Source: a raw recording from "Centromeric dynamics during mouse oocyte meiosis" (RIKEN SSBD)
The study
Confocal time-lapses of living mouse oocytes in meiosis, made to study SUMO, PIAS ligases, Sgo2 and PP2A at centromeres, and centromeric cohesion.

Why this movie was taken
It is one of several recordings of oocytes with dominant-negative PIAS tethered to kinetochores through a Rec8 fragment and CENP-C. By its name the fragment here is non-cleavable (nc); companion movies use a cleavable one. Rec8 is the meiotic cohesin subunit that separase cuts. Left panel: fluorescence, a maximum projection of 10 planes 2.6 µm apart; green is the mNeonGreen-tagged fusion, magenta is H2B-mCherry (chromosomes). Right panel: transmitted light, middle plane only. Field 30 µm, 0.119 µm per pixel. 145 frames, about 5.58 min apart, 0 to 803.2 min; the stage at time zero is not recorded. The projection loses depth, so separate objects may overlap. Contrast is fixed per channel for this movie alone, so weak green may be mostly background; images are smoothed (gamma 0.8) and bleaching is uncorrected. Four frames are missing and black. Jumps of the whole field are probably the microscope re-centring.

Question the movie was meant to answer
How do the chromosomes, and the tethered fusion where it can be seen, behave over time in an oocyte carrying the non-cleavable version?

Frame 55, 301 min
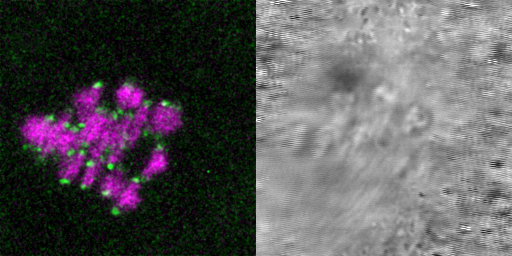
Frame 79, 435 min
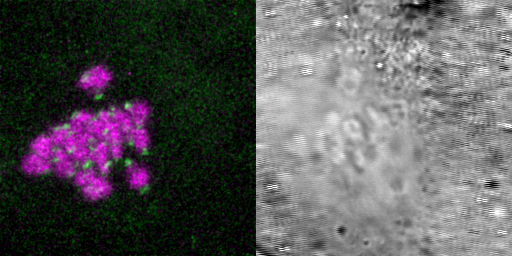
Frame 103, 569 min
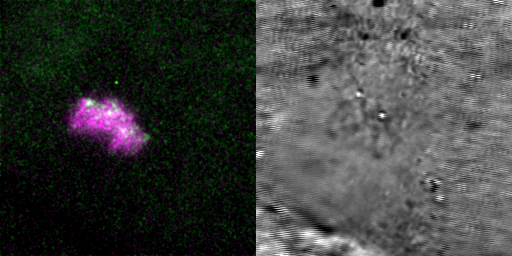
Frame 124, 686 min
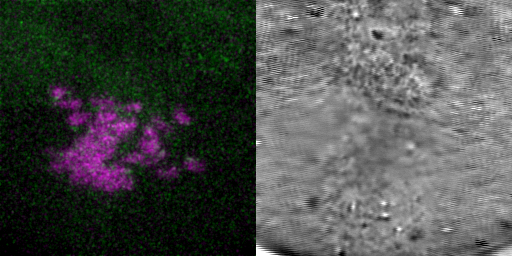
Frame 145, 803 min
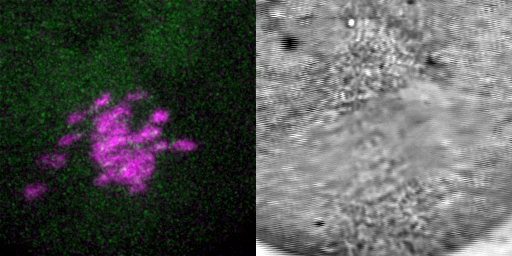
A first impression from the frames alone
Condensed bodies persist on both sides of the meiosis II band, some as rods parallel to the spindle streaks. Seen: at 708, 731, 753, 775 and 803 min, small bodies lie off both sides of the main mass and change position between the sampled frames. By 775-803 min several are thin rods parallel to the streaked, granule-poor zone. Known: a single chromatid has one kinetochore and cannot bi-orient, while an intact sister pair can settle on the plate. Inference: rods pulled lengthwise toward either pole fit some prematurely separated sisters, which bears directly on centromeric cohesion. Mono-oriented pairs or slow prometaphase II could look alike.

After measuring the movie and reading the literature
Sister chromatids come apart too early in eggs
In four of four mouse eggs where a blocking protein stays fixed to the chromosomes, small chromosome bodies scatter to both sides during the second division, and in three of the four most are about the size of a single strand, while two eggs with a cuttable blocker form a tidy plate.

Not testable here: cohesin, kinetochore number and spreads; green foci were too weak to count. What follows is about where chromatin lies and how much each body holds.

An oocyte entering meiosis II should hold 20 dyads, each a pair of sisters joined at the centromere, and line them up on a plate. In L7, after an anaphase I with polar body, the chromatin stays compact until about frame 106 and then unravels. From frame 118 to the end, small bodies or bumps lie on both sides of a loose band in 26 of 28 frames. Fully detached bodies occur in 24 of 25 late frames. Elongated ones tend to follow the band's normal (59% within 30°, chance 33%), in this movie only.

The contrast follows the construct in the six oocytes examined. All 4 non-cleavable oocytes have 2.3-3.3 detached bodies per frame over their last 25 frames; the 2 cleavable ones have 0.08 and 0.04 and make plates. Misalignment carried over from meiosis I does not explain this: L5 and L18 were nearly aligned before anaphase I and still scattered, although L7 and L4 did have off-plate bivalents.

Size then asks whether the bodies are single chromatids. Most detached-body observations hold under 0.035 of the set in L7 (51/58), L4 (50/67) and L18 (54/67), where one chromatid is 0.025 and a dyad 0.05. No detached body was so small before anaphase I in these three movies (0 of 49). Against this, L5 has only 26/82, and cleavable L44 shows 7/17 small pieces, so size is not a perfect label. Sightings repeat over frames. The projection with planes 2.6 µm apart can dim or hide bodies, but it treats both constructs alike and cannot produce the contrast.

The first reader's wording, 'some prematurely separated sisters', is therefore supported for L7, about 85% likely, with intact mono-oriented dyads probably mixed in. Lost cohesin and retained PIAS(dn) as its cause are inferred.

It is not new. The record fits Ding et al. 2018 (reference), whose title states that a post-anaphase SUMO pathway maintains centromeric cohesion into meiosis II. I could not open it. The nearest paper opened, PMC12436617, cites it for the need for SUMO and PIAS after anaphase I and shows single chromatids at metaphase II from another cause. By its design this movie was most probably made to show this result.

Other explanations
(a) Intact dyads, mono-oriented or in slow prometaphase II. Against: chromatid-sized bodies in 3 of 4 movies; scatter still present about 280 min after anaphase I, when L44 and L52 hold plates. For: L5 is mostly dyad-sized or larger; 5 of 58 observations in L7 are dyad-sized. About 9% as the main cause in L7; a contribution is likely.
(b) A general alignment defect of the construct, already present in meiosis I. For: L7 and L4 had detached bivalents before anaphase I (1.45 and 0.75 per frame). Against: L5 and L18 were nearly aligned then (0.05 and 0.25 per frame) and still scattered later. It would not make bodies chromatid-sized. 3%.
(c) Projection, plane spacing or threshold artefact. A 2.6 µm plane spacing can dim a small body and overlap can hide bodies, so counts are minima and sizes uncertain; but the same projection gives plates in both cleavable oocytes and the result holds over three thresholds and three gaps. 2%.
(d) Premature anaphase II, or polar body or fragmented chromatin. No two stable sets move apart; the L7 polar body lies at the lower left at frames 110-114 and later leaves the field. Larger pieces in L5 may be polar body chromatin. 1%.
Differences in expression or light dose between the constructs are not excluded.

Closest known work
Nearest opened: PMC12436617 (passages): cites Ding et al. 2018 for SUMO and PIAS in cohesin maintenance after anaphase I, and itself shows many single chromatids at metaphase II, in spreads, when cyclin B1 inhibition of separase is removed. Same outcome, different cause. What is left beyond it is only live scatter and sizes in these six oocytes, not a new principle.
Ding et al. 2018, Curr Biol, no PMC id found, NOT opened: probable source of these movies; conclusion known here second-hand.
PMC5612927, opened (passages): Mps1 inhibition mislocalises Sgo2; single sisters in 82% of oocytes in spreads after meiosis I. Same outcome, protection lost earlier.
PMC8629431, opened (passages): live H2B-mCherry films of chromosomes converted to single chromatids after meiosis I once centromeric REC8 is cleaved. Same kind of result by another tool.
PMC8013787, opened (passages): normal dyads become single chromatids only after activation.
PMC5454377, abstract only: premature sister separation in aged meiosis II oocytes.

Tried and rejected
Green foci as a kinetochore count: about 2 per bivalent in the non-cleavable movies, but none on 20 of 30 L7 meiosis-II bodies, and undercounts in the cleavable movies; cannot decide (an earlier run, a check, printed nothing). Radius of gyration and largest-component fraction: confounded by face-on versus edge-on plates. Protrusion counts: also score in cleavable movies. Rod angle in other non-cleavable movies: near random, so the rod claim stays with L7. Cleavable L52 for size: 1-8 isolated bodies, integrated ratio 0.76-0.89, brighter than in meiosis I; not relied on. Detached-body counts just before anaphase I: inflated in L44 (2.75 per frame) because the chromosomes are face-on and separate. The first detached-body count (L7 2.52, L44 0.56) did not exclude edge bodies and is replaced by a check. Anaphase I times for L4 and L5 are approximate, so the last-25-frames comparison was added.

